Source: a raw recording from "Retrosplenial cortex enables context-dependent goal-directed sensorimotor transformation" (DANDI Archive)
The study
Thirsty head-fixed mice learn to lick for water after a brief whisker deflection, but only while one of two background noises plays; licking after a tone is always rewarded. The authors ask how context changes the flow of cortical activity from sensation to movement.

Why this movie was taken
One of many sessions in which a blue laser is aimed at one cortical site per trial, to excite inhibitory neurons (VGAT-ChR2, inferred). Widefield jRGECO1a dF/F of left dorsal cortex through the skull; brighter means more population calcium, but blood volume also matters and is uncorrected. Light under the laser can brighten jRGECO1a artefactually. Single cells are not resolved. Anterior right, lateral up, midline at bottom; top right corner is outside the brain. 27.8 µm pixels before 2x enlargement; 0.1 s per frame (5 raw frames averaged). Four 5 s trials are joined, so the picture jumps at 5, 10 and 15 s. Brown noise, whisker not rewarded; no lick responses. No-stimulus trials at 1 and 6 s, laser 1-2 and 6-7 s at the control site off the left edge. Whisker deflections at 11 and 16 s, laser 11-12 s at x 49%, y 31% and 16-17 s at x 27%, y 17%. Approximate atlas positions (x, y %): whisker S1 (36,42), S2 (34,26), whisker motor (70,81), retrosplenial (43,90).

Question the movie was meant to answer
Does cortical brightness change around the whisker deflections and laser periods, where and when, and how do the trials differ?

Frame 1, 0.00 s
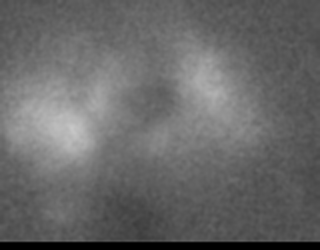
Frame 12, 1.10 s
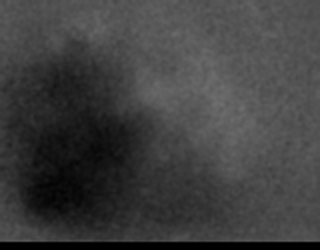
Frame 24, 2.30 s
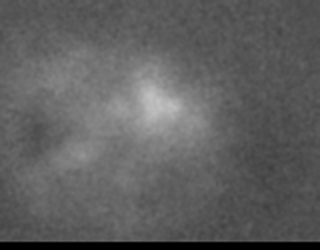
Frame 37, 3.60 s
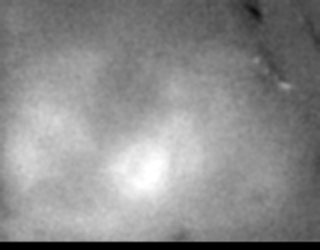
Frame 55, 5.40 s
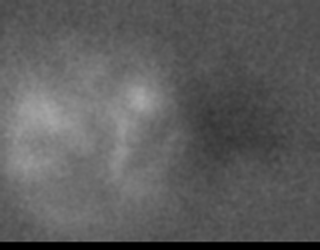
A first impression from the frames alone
One cortical patch can oppose its surroundings: a dark hole when neighbours are active, a bright island when they are silent. Seen: at 0.0, 10.0, 13.0 and 15.5 s a small weak patch lies among active neighbours. At 9.0 s, with no laser scheduled, nearly the same place is a round bright island inside one of the deepest frontal troughs. It is bright again at 19.9 s. The 9.0 s island is not described in the notes. Inference: this may be a discrete module, perhaps S2, nose or lip cortex, driven by its own thalamic input or inhibited by its neighbours. Much of the weak area attributed to laser silencing at 11-12 s, and of the bright spot there, may overlap with this intrinsic patch. The exact centres differ slightly between frames, so it may be more than one patch.

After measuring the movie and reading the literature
A patch of touch cortex sometimes flickers alone
A patch under a millimetre wide, probably in the face part of the mouse's touch cortex, now and then brightens or dims differently from its neighbours, but in all five calcium movies it mostly rises and falls with them.

In an awake mouse waiting in a licking task, the first reader saw a small piece of cortex, between the whisker and tongue/jaw parts of primary touch cortex, look dark among bright neighbours and bright among dark ones. Does it oppose its surroundings?

Not as a rule. In the test the reader proposed, removing the global signal and correlating the patch with a ring around it, coupling stays positive in all five calcium movies, from two mice: +0.73 to +0.80 in the main movie and +0.65 to +0.94 in the others, for every ring and centre tried. Injected opposition turned the test negative only when strong, and light scatter favours positive values, so weak inhibition by neighbours remains untested. Sign-opposed frames exist in four of five calcium movies, at most 10 of 187.

The most striking frame is real. At 9.0 s a spot about 0.6 mm wide stands at +0.9% while its ring is at -1.5%, the highest contrast of 174 laser-free frames. Only 2% of positions in this movie match it, but in the other four calcium movies this position is not unusual for such islands. Because the next trial aims its laser almost there, a stray pulse was the first suspicion. The spot is about 160 µm from the laser spot, is preceded by weak discs and then spreads, and comparable islands occur in a movie of the same mouse with no laser listed. A stray pulse is unlikely, but no laser log could be read.

Holes occur at 0.0, 10.3, 13.0 and 15.6 s with centres that wander by about half a patch. The listed 10.0 s frame has none at the island, and at 19.9 s the patch is bright among bright neighbours.

What remains is a region less tied to its neighbours than most in raw correlation in five of five calcium movies, though ordinary in residual coupling in one, rec_16214127. A local component is found there in five of five and not in the one tdTomato movie. Whether its borders are sharp is unsettled: none in the main movie, an anterior jump in the others. A shared signal plus a local one suffices to make occasional islands and holes. The cause, and a nose, lip or whisker identity, are inferred from position and untested.

The dark zone during the 11-12 s laser lies mostly elsewhere, with 5% inside the patch. The bright laser spot does cover it.

The source paper maps resting correlations among named areas without describing this patch in the passages read. Localized, partly independent activity in mouse S1, including mouth cortex, is established (also 35, 36). This is an ordinary example.

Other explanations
1. Opponent patch, suppressed by neighbours or with its own thalamic drive. Strong continuous opposition contradicted in 5 of 5 calcium movies. Weak inhibition, or opposition confined to rare moments, is not excluded: the injection test misses it, and sign-opposed frames occur in 4 of 5. About 12% for a rare or weak form.
2. Leaked or parked laser pulse at the next trial's target (49%,31%), 9.0 s island only. Needed test: the laser and galvo log, not available. For: place and shape are close, and the widths are similar (sigma 18.9 against 14-17 px). Against: centre (156,84) against (162-166, 71-76), about 12 px or 160 µm apart; weak discs in frames 89-90 and spread at 92, whereas the laser spot stays put; no matching spot late in trial 3 at trial 4's target (DoG at most 0.36 against 1.0-1.2); comparable islands in rec_16214127, with no laser listed. About 7%.
3. Uncorrected blood signal. Needed test: a reflectance channel, none. The island lasts 0.1-0.2 s and the tdTomato movie shows none; slower holes could contain some blood signal. About 4%.
4. Movement: no matching edge shift at frame 91 by eye; not measured. About 2%.
Laser overlap claim: the dark zone at 11.7-12.0 s is mainly elsewhere (local minimum 39%,46%; 5% of it within the patch disc, 16% of the disc dark). The laser's bright spot hides the patch itself, so its silencing there cannot be judged.

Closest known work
Nearest: PMC7179949 (opened, passages). LocaNMF extracts localized components within atlas regions of mouse cortex, including SSp-mouth, often several per region and consistent across sessions. Same: partly independent subregional signals in S1. Left as new: only the description of single-frame islands and holes at this spot, which needs no new mechanism.
PMC5328594 (opened, passages): spontaneous GCaMP motifs and seed maps, mouth and nose S1 named. Same: regional spontaneous motifs. Differs: spike-triggered averages, no patch-ring test.
PMC7026117 (opened, passages): spontaneous limb and barrel S1 depolarizations by voltage dye. Same: local spontaneous sensory motifs. Differs: body parts and dye.
PMC8385384 (opened, passages): flow maps of spontaneous activity; method.
PMC11109213 (not opened, abstract): lateral inhibition shaping modules in juvenile ferret cortex; the suggested mechanism, in immature cortex.
PMC13313688 (opened, passages): source paper, see above.

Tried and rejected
Seed-blob position alone: circular. Patch-to-frontal partner (74%,64%): r = 0.29-0.76 in calcium movies, but chosen from the same maps, and tdTomato gives 0.88, so not used. Sliding seed: main movie shows no boundary, the four others a jump anteriorly. Counts of holes at a fixed threshold (13 in main) fall within the 5-95% range of other positions. Partial correlation with a far-field global signal in the tdTomato movie failed.
Could processing make it? The per-pixel 25th-percentile subtraction sets an arbitrary zero, so 'dark' and 'silent' are relative, but it cannot change correlations over time. 0.8 px smoothing is far below the patch size. Averaging 5 frames hides order within 0.1 s. Four excerpts of 5 s and picked frames favour striking coincidences. At most 8% of pixels saturate at black, in frames other than 91. Scattered light and skull blur raise patch-ring coupling, which works against detecting opposition.

